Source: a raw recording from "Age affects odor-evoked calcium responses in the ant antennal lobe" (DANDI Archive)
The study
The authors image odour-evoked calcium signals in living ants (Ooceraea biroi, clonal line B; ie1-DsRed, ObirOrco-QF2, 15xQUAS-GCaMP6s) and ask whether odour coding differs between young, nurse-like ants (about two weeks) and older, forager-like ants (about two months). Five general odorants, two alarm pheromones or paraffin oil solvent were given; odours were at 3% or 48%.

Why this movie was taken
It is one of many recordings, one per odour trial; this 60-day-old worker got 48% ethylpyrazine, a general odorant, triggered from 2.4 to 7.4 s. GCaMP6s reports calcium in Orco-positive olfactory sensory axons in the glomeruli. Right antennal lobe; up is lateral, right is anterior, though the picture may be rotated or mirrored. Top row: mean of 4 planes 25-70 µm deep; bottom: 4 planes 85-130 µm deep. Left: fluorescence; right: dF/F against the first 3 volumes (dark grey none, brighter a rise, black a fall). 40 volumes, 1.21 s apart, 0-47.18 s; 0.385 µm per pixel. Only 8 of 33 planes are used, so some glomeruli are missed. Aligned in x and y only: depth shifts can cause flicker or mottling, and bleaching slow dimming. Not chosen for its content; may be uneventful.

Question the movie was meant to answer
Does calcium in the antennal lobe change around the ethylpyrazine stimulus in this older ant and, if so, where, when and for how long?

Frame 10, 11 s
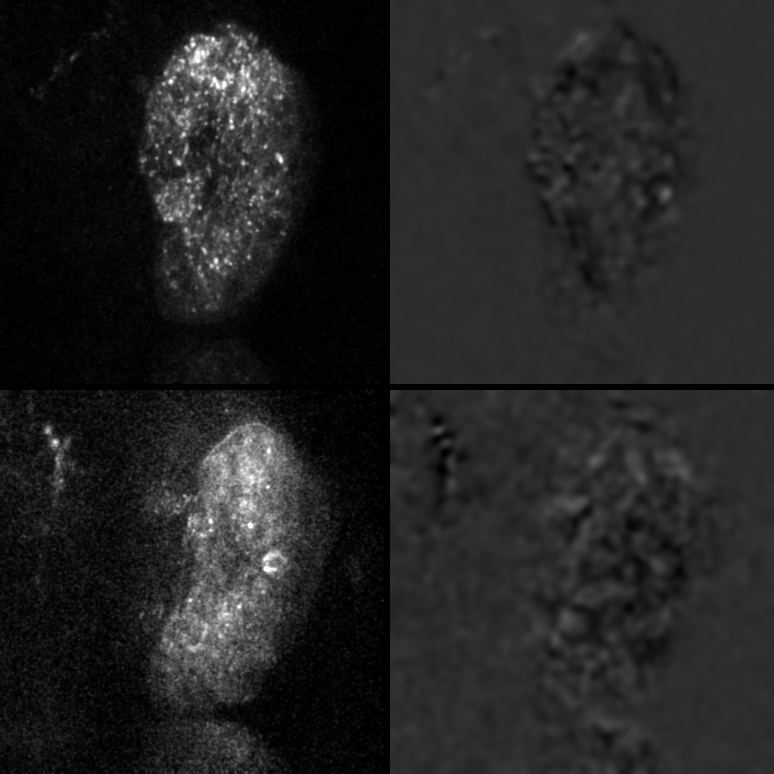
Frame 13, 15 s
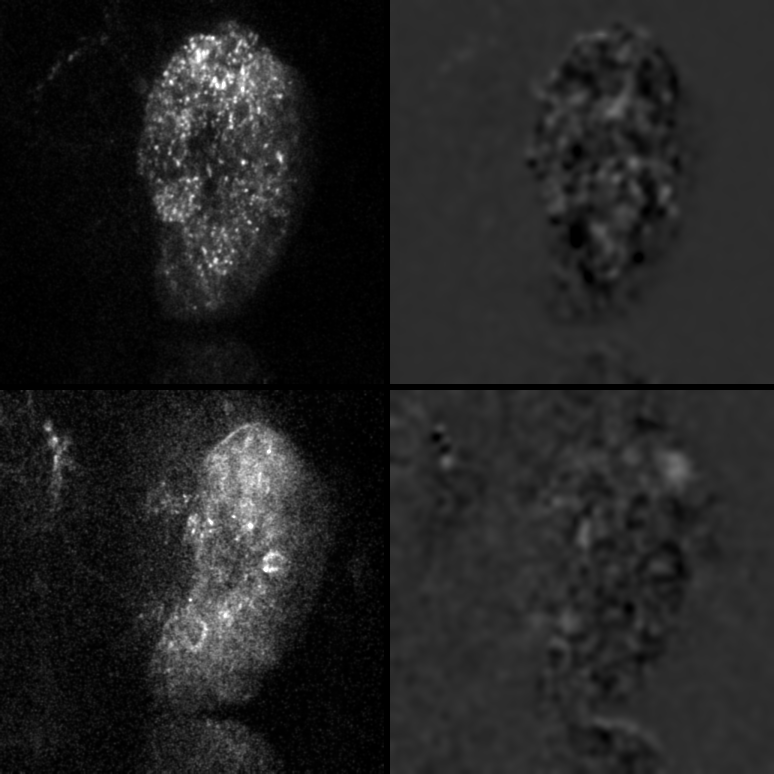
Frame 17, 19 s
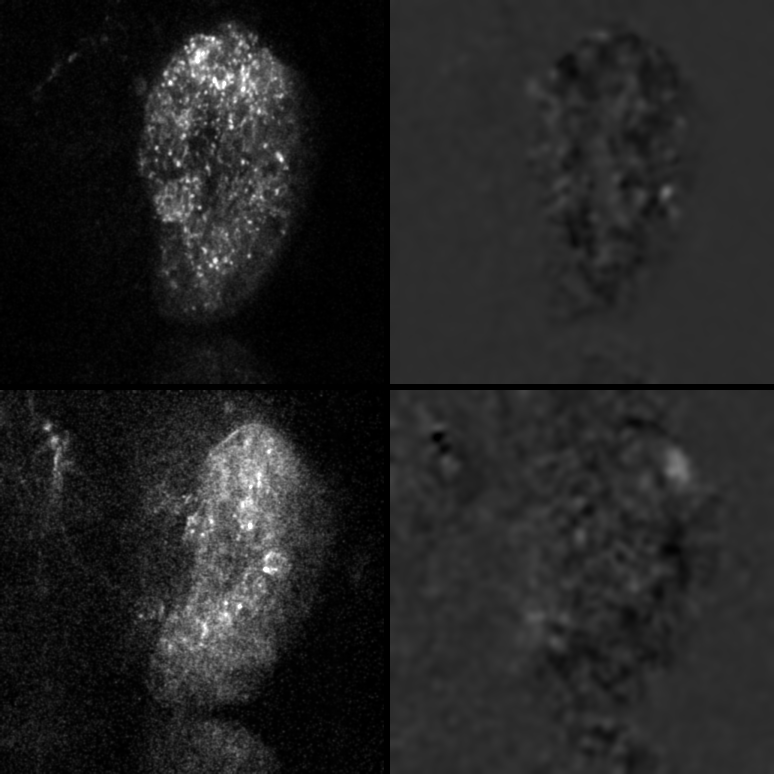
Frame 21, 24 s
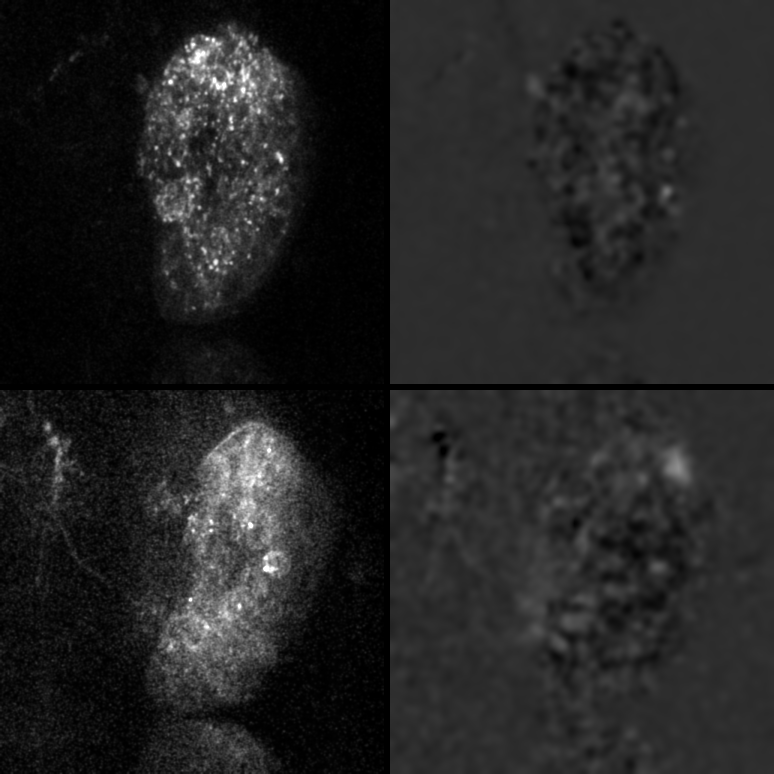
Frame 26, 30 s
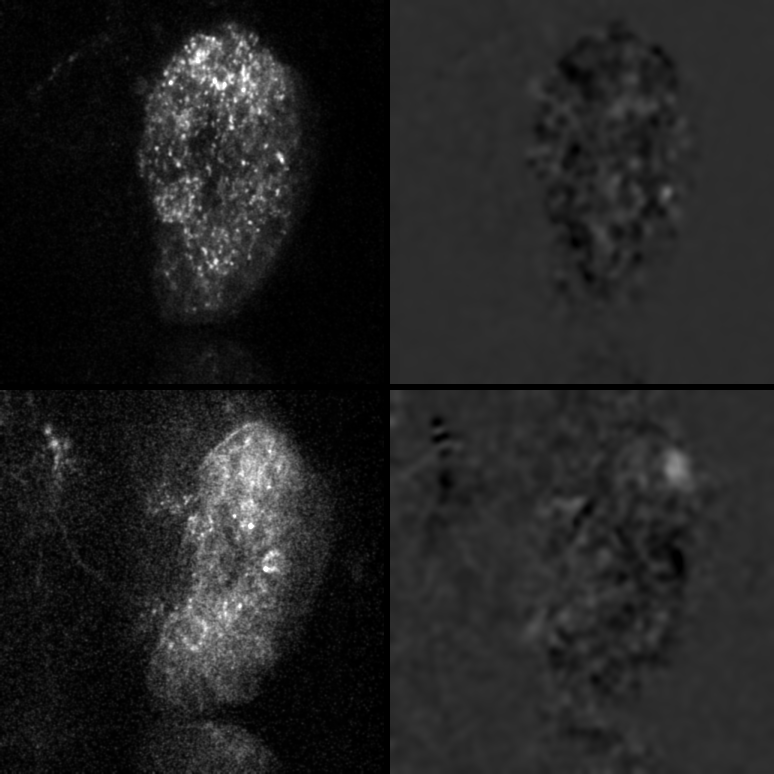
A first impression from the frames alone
One deep glomerulus-sized patch climbs slowly and stays raised for over 30 s after a 5 s odour pulse. Frames: the patch leaves baseline at about 10 s, reaches about 32% by 15 s, plateaus near 40-50% from 24 s and is still about 39% at 47 s. It is compact again at 40, 44 and 47 s, whenever the deep neuropil returns, while the neuropil just around it is only about 5% up. Established: GCaMP6s signal falls within seconds once calcium entry stops, so a plateau this long needs continued entry. Inference: tonic firing in one receptor class, perhaps driven by odorant that leaves the sensilla slowly or by a very slowly closing receptor. Two other older ants of the study gave a plateau in one deep glomerulus to the same odorant, and 3-hexanone raised this spot in this ant. Against it: the repeat ethylpyrazine trial on this ant was under 20%, and a standing depth offset in dim edge tissue could also last.

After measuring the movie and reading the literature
One smell patch stays lit after odour ends
In three of three older ants given a five-second puff of ethylpyrazine, one deep spot in the smell centre brightened slowly and was still bright about 40 seconds later, but a second trial in one of these ants was only weak, and odour that arrives late and lingers could explain how long it lasts.

Two things are missing and matter most: no solvent or calcium-insensitive control was available, and no odour time course was measured. What follows is about what is seen; why it lasts is untested.

Ants sort odours by which glomeruli, the ball-shaped endings of one class of sensory neuron, become active and for how long. After a five-second ethylpyrazine stimulus, one deep patch about 11 µm wide in this old worker left baseline at about 9-10 s, reached 35% by 14.5 s, peaked near 54% and averaged 44% over the last five volumes. It was falling slightly by then. A second, dimmer spot at the lower-left edge also rose, but fell back to 17%.

Could the data handling produce it? Each deep picture averages four planes aligned only in x and y, so tissue moving in depth can change a patch. A slow lobe-wide drift does overlap in time. I therefore subtracted the lobe's shared motion, scaled by fast frame-to-frame changes: the patch kept 50-63%, while no control position exceeded 26%. Baseline-like volumes still read 31-47%. The strongest 3-hexanone spot in this ant is about 1.3 µm away. Averaging could blend neighbouring glomeruli and hide others between planes, and the 47 s excerpt hides recovery.

Does it repeat? A dominant, slow, lasting deep spot occurred in 3 of 4 ethylpyrazine trials and 3 of 3 old ants. The other two ants peaked at 168% and 141% and kept 63-69%. The same ant's other trial was weak, 11% raw and barely above controls after correction. The spots were not registered between ants.

At the same site, one trial each, 3-hexanone kept 0.31 of its peak (0.22-0.39) and ethylpyrazine 0.75 (0.60-0.90). Clearance alone would be expected to act alike on both. The remaining causes are odour-specific: vapour arriving late and lingering, or a receptor that lets go slowly. The late onset favours delivery here; one other ant, starting at 6 s, does not. Methods passages read give valve timing, no odour profile.

The source counts ethylpyrazine-responsive glomeruli, maps peaks over frames 9-14, says ethylpyrazine activates none of six focal glomeruli, and remarks on slow decline for 3-hexanone in PGb of old ants; figures were unavailable. The nearest paper opened, Boyle and colleagues, shows minutes-long tonic firing in flies and likens it to pyrazines of Montague and colleagues, which could not be opened. Best filed as a likely ant case of a known kind.

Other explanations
1. Standing depth offset. For: a slow component of the rest of the lobe drifts over the same seconds, and two components fit 75% of patch variance; late frames contain real depth excursions. Against: correction learnt from frame-to-frame motion leaves the patch; volumes most like baseline (14, 16-20, 29) still read 31-47%; displaced volumes 36, 38, 39 read 31-41% against 41-52% in neighbours; 3-hexanone coincidence. Under 10%. Depth motion uncorrelated with the fast motion is not excluded.

2. Delayed or prolonged stimulus (vial, tubing, antenna). For: onset about 9-10 s, after nominal valve closure, versus about 5 s for 3-hexanone at the same site; one other ant rises steeply only from 9.7 s; the passages of Methods read give valve timing but no odour profile. Against: the third ant begins at 6 s; the weak second trial. Leading cause of the duration.

3. Residual 3-hexanone contamination. For: same glomerulus, smaller response; trial order randomised and unknown here. Against: two other ants' ethylpyrazine spots exceed this ant's 3-hexanone response. About 5-10%.

4. Indicator or calcium clearance peculiar to this glomerulus. Against: at the same site 3-hexanone keeps 0.31 of peak (0.22-0.39), ethylpyrazine 0.75 (0.60-0.90). One trial each, and the peaks differ (124% and 54%), so nonlinear clearance is not fully excluded. About 5%.

5. Bleaching or display scaling cannot raise one patch in raw fluorescence. Excluded.

6. Projection and excerpting: see full report.

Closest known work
Nearest opened: PMC4735300 (Boyle 2016, passages read). A 0.5 s odour pulse gives tonic firing for minutes in fly Or42b neurons; the text likens this to pyrazine ligands of other fly receptors, citing Montague 2011. Same: brief pulse, receptor-neuron response far outlasting it, dependence on the odorant. Differs: fly, spikes, immediate phasic onset, masking of later responses. Left as new: the ant, the glomerular calcium plateau, and this odorant, with the cause unproved.

PMC3116233 (Montague 2011, 'some supersustained'): could not be opened; known only by title and Boyle's citation. Perhaps the closest precedent.

PMC5960692 (passages opened): calcium in fly sensory-axon glomeruli, with on, off and prolonged classes. Differs in species, odours and 10 s stimulus.

PMC2841603 (passages opened): Camponotus projection neurons, return over several seconds and some prolonged tonic components. Differs: second-order neurons, shorter.

PMC11265976 (source, passages opened): slower 3-hexanone decline in PGb of old ants; different odour and, by its text, a different glomerulus.

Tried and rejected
Elevated baseline from an unfinished plateau as the reason for the weak same-ant trial: patch-to-lobe baseline is 0.78 there and 0.77 here, no sign of carry-over. Counting the weak trial as a repeat: its raw plateau is 11%, exceeded by 0.4% of far positions; after drift subtraction it is 24-35%, only just above the control maximum of 22-29%. Its largest spot in the raw map lies elsewhere (row 88, column 253). Calling this the only rising spot: rejected, see the lower-left edge spot. Reading the drift subtraction for 3-hexanone (30-53%, control maximum 30-47%) as evidence: rejected, since many far glomeruli respond and so real signal is removed. Young-ant movie as a negative: baseline depth jumps. The same identified glomerulus across ants: similar flank position only, not registered. Age as a cause: no young ethylpyrazine movie. The authors' earlier paper: the id tried, PMC10334690, could not be opened and a search did not return it.

